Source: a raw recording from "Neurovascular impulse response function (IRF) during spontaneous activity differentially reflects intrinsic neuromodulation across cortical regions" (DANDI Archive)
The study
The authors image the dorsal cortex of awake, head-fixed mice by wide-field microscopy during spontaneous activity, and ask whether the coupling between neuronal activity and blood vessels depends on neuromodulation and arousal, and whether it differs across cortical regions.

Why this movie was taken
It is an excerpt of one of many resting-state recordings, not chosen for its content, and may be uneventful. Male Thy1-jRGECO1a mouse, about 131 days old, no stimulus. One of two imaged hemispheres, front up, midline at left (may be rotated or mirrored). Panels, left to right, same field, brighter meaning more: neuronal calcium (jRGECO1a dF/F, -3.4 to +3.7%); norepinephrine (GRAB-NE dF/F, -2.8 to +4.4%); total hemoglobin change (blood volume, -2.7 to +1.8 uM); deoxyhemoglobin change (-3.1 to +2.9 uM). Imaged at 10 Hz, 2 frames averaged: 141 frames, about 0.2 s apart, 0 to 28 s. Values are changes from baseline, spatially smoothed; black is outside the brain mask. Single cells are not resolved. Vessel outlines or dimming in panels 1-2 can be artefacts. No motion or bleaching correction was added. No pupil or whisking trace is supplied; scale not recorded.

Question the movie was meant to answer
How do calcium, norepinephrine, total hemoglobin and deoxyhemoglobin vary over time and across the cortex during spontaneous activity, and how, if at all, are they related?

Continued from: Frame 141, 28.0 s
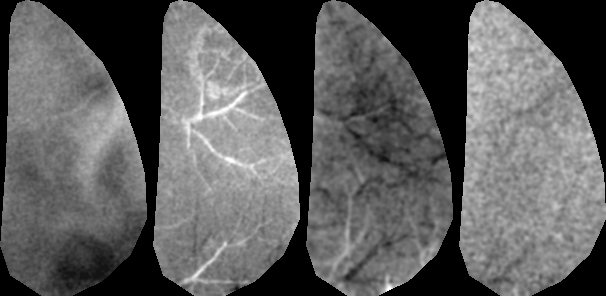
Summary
The cortex behaves as a neurovascular unit: neurons set local oxygen demand, arteries adjust inflow, veins carry away deoxygenated blood, and norepinephrine may set vascular tone across wide areas. Neurons alternate between shifting local patches, often lateral activity beside a suppressed oblique central band (0.0, 19.8 s), and brief widespread activations (2.8, 9.8, 20.6, 25.0, 26.2 s).

Blood volume repeatedly falls and recovers, with lows near 4.4 to 4.8, 6.8 to 7.6, 11.6 to 12.0, 14.4 to 14.8 and 23.2 to 25.0 s and another at 27.8 to 28.0 s. The swings are hemisphere-wide; the deepest deficits lie around an anterior-to-middle vessel tree that is largely venous. Deoxyhemoglobin opposes volume about 0.4 to 0.6 s later, and the crossing vein often clears last (15.6 s), as expected of venous washout.

GRAB-NE moves opposite to blood volume almost simultaneously, and in the first five losses volume falls with it or slightly before it. Its largest rise (23.4 s) comes after the blood has already gone. Widespread activations are followed by fuller blood, but refilling at 5 s has no widespread calcium rise before it, and at 9.8 s it starts first. Local and brain-wide influences therefore probably combine.

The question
The movie answers this partly. Calcium varies fastest and most regionally; GRAB-NE and hemoglobin vary more broadly, with vessel detail. Across the hemisphere, blood volume follows calcium by about 0.4 s (correlation about 0.5) and the deoxyhemoglobin fall by about 1 s, clearest at 20.6 to 21.8 s; yet filling precedes the 9.8 s event, so calcium alone does not predict it. GRAB-NE is inverse to slow changes in blood volume everywhere (correlation about -0.9), with no lead: it trails by 0.1 to 0.2 s on average, though sensor delay could hide a short lead.

Absorption could produce such a mirror, and hemodynamic occlusion contaminates GRAB signals in other work [PMC12119086]. Against absorption alone, GRAB-NE jumps at 23.4 s with steady volume, and an anterolateral ring swings about 1.6 times as much as its surroundings at equal blood change. Other GRAB-NE recordings of this dataset show the same near-simultaneous inverse relation, while a GRAB-ACh recording rises with volume. Constriction by norepinephrine is known, since it contracts vascular smooth muscle and pericytes [PMC12516802], but simultaneity does not show it here. Abrupt exceptions (25.0 s), movement and the missing arousal trace prevent causal conclusions, and 28 s gives few cycles.

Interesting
1. Lateral cortex and the oblique band often oppose each other (0.0, 19.8 s), occasionally in reverse (26.0, 28.0 s). This could reflect competing thalamocortical drive or surround inhibition. I am moderately sure of the pattern, not the cause. Map areas by sensory stimulation, track whisking, and silence lateral cortex or its thalamic input.

2. Norepinephrine pulses at 23.4 s, after blood volume has bottomed. It may sustain constriction begun by something else, or both may follow a common arousal signal. I am fairly sure of the order, less that the pulse is free of optical contamination. Record pupil and whisking, image a norepinephrine-insensitive green fluorophore, measure arteriole diameter by two-photon imaging, and block adrenergic receptors locally.

3. Widespread calcium events differ in order: the 20.6 s event starts anteriorly and ends posteriorly, the 26.2 s event runs the other way, and the 25.0 s event shows no clear front-to-back order. This could be travelling waves or areas joining in a variable sequence. Confidence is low: each spans two or three samples. Image faster, average many events, and compare with electrode recordings and a calcium-insensitive fluorophore.

